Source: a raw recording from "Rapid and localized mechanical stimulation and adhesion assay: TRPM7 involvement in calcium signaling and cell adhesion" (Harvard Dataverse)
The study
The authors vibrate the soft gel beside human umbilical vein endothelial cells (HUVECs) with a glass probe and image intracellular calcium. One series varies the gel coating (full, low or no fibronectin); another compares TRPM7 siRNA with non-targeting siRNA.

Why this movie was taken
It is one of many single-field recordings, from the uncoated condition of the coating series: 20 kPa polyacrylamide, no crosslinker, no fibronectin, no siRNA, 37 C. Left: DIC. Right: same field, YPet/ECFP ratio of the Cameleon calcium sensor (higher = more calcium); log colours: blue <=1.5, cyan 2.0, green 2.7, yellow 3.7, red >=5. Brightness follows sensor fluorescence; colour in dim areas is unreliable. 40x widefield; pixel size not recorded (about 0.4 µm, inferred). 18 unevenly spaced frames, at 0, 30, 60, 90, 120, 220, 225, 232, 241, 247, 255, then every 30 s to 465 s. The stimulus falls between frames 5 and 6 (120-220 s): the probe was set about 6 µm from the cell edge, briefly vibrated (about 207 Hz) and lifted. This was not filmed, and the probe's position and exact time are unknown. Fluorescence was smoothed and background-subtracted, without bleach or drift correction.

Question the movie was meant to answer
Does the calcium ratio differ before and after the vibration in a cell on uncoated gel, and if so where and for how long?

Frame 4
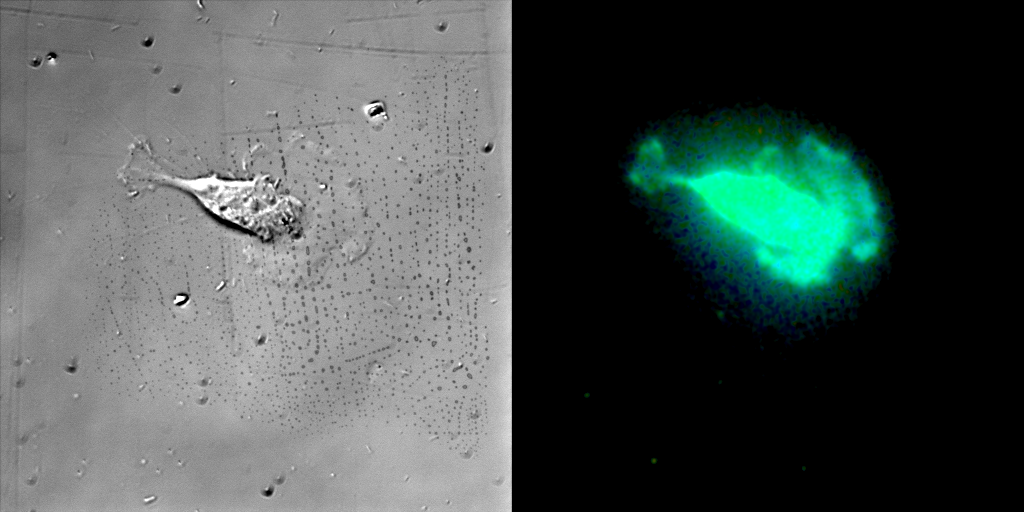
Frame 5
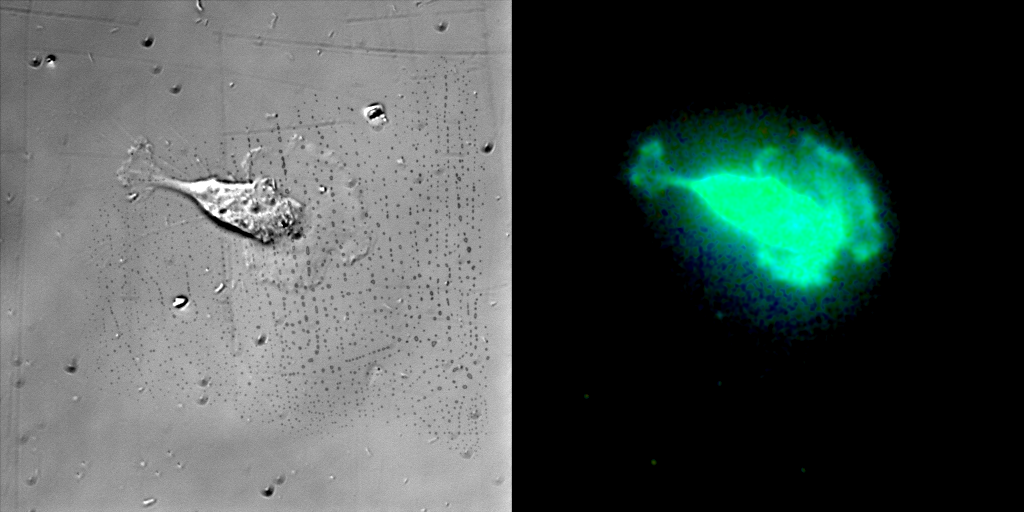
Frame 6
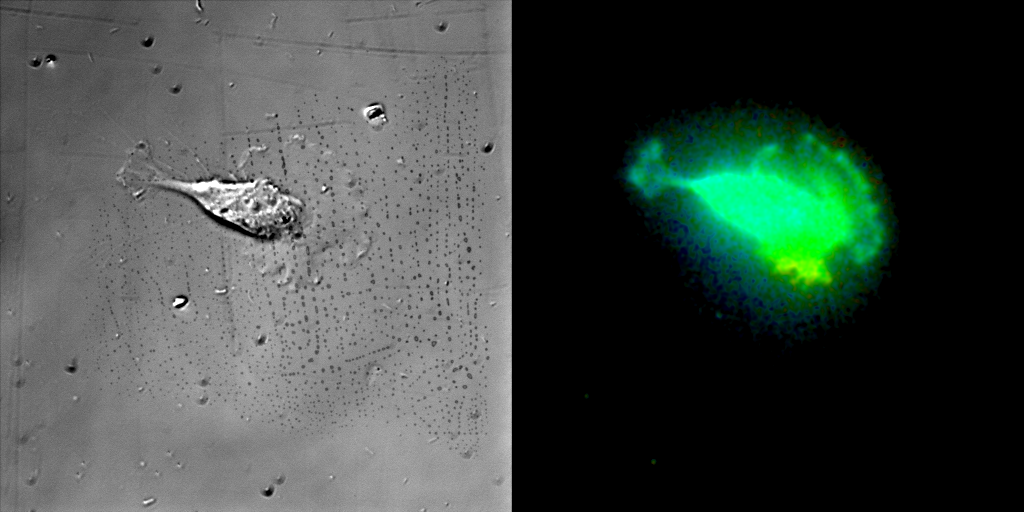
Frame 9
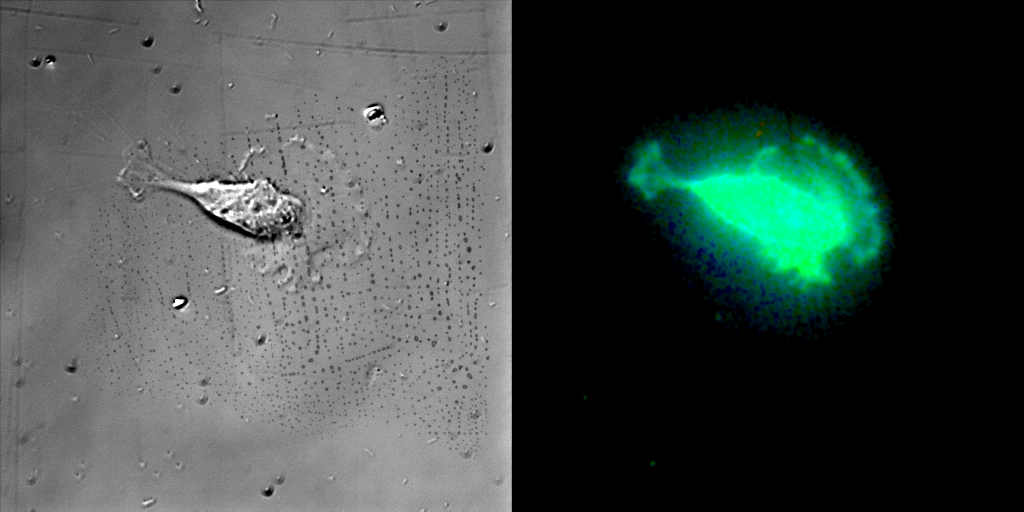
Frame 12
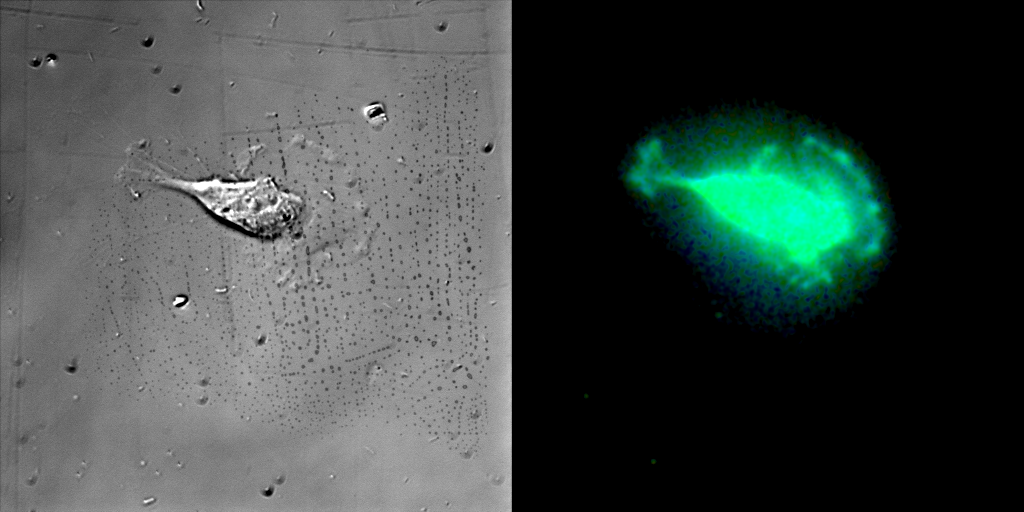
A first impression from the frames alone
Calcium response confined to the lamellar half, steepest in one lobe, with no visible rise at the opposite pole. Frames: the lobe reads about 3.0 (patches 3.2-3.5) in the first frame after vibration, against about 2.2 before. The ratio grades down through the granular end, while the mid-body, process and fan stay at rest. Equally dim regions beside the process barely change, so dimness is a poor explanation. Known: in fibronectin-coated HUVECs a similar vibration mostly gave cell-wide rises that needed ER release (PMC3203865). Inference: on uncoated gel this cell may have had entry without ER amplification, or the frame may show the slow-clearing remnant of a wider response. The probe position is unknown, so the lobe may simply have been nearest.

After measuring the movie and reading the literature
Calcium rises only near one cell edge
In the first image after a nearby vibration, calcium in this poorly attached blood-vessel cell was raised on one side only and faded within about 25 seconds, which matches the local response that the authors already describe near their probe.

What caused this rise cannot be tested here: the probe is not visible, the vibration is unfilmed, and there is no drug, calcium-free or unstimulated-pause control.

What is seen is clear. The cell has a thick body, a thin process ending in a fan at the left, and flat lamellae at the right and below. In the first image after the pause the lower lobe rises from about 2.2 to 2.98, the granular end and right lamella rise 13-15%, and the mid-body, process and fan do not change. The excess falls smoothly with distance. Except in the dimmest pixels, left-side regions of equal brightness stay within 1%. Blur and out-of-focus light soften the gradient but are unlikely to create it.

Three of five other movies also show a one-sided rise after the pause, but only one, uncoated C1, is a clear repeat. C6 is weak, FN C1 has an unstable baseline, C5 barely changes, and the one coated cell shows a cell-wide wave. In all five responding cells the hot side faces the lower image edge, and the group's 2011 paper places its probe below the cell. So the lobe was probably just the nearest edge, which is an inference made after the fact.

Of the first reader's three readings, nearness is best supported. A slow-clearing remnant is less likely: in the coated cell the near zone clears last, whereas here the lobe loses its excess proportionally fastest. In C1 outward spread is filmed directly. The same test is neutral in C6 and FN C1. A spontaneous event stays possible, because unstimulated rises occur in three of six movies, including a late one in this cell. Entry without ER amplification is untested.

The source paper already reports this: most responses are transient, near the probe tip and weaker farther away, and uncoated gel gives about 20% of the control response. The 2011 paper defined local and global responses, with 20% local in untreated cells and mostly local ones after ER or PLC block. By approximately its criterion this cell is local, with far/near 0.26.

What remains is a question: does poor adhesion reduce the spread of the response as well as its size? Of four uncoated cells, two were local, two did not respond and none was global. With a single coated cell opened, that is not a result.

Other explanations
1. Slow-clearing remnant of a cell-wide rise, about 10%. For: the one coated cell passes through a one-sided stage while clearing (area above 1.15x: 98%, 71%, 37%, 22% in frames 9-12). Positive control for the test: in that cell the near zone clears last (at frame 11, near excess 1.23 against far 0.11). Against: in this cell the lobe clears proportionally fastest. Not excluded, because the stimulus time is unknown.
2. Spontaneous local event that fell in the pause, about 12%. For: unstimulated rises occur in 3 of 6 movies: local in C6 (frames 1-2 and 15-17, p99 1.31-1.58), wide in FN C1 (frames 2-3), and a late local rise in this cell at 435-465 s. Against: baseline quiet in 5 of 5 frames here; first-frame timing in 5 of 6 movies; shared lower side in 5 of 5 responders, whereas C6's spontaneous rises were at its upper edge.
3. Movement, thickness or dim-light artefact, about 3%. For: the lobe retracts between frames 5 and 6; the dimmest bins are less clear. Against: the ratio returns to baseline while the lobe stays retracted, and bright matched pixels show the rise.
4. Intrinsically sensitive lamella rather than nearness to the probe: cannot be separated here, and could add to the leading explanation.

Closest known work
PMC4422584 (opened; source, nearest): same assay, cells and local response near the probe, weaker on uncoated gel. It does not compare response area between coatings in the text read.
PMC3203865 (opened): HUVECs on fully coated gel with sideways vibration; 80% global and 20% local; mostly local after thapsigargin, U73122, Gd3+ or ML-7; probe below the cell in the image. Same local pattern; differs in coating, probe motion and drugs.
PMC6685976 (opened, selected passages): Piezo1 calcium flickers at high-traction sites without outside force. Bears on the spontaneous-event rival; different cells and method.
Left as new: nothing about the local response itself; only an untested question about spread against coating.

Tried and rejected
Dimness: rejected for pixels of brightness 90 or more, less clear below. Drift: at most 0.5 px in DIC. Display saturation: absent in this movie's frame 6, but NORMAL C3 plateaus near the scale limit in its first frames, so its peak is clipped. Cell-wide remnant: disfavoured in this cell, with NORMAL C3 as positive control; the same test was neutral in C6 and FN C1. FN C1's thirds ratio is unreliable because of wide rises in frames 2-3. Four searches gave nothing closer than the two vibration papers.

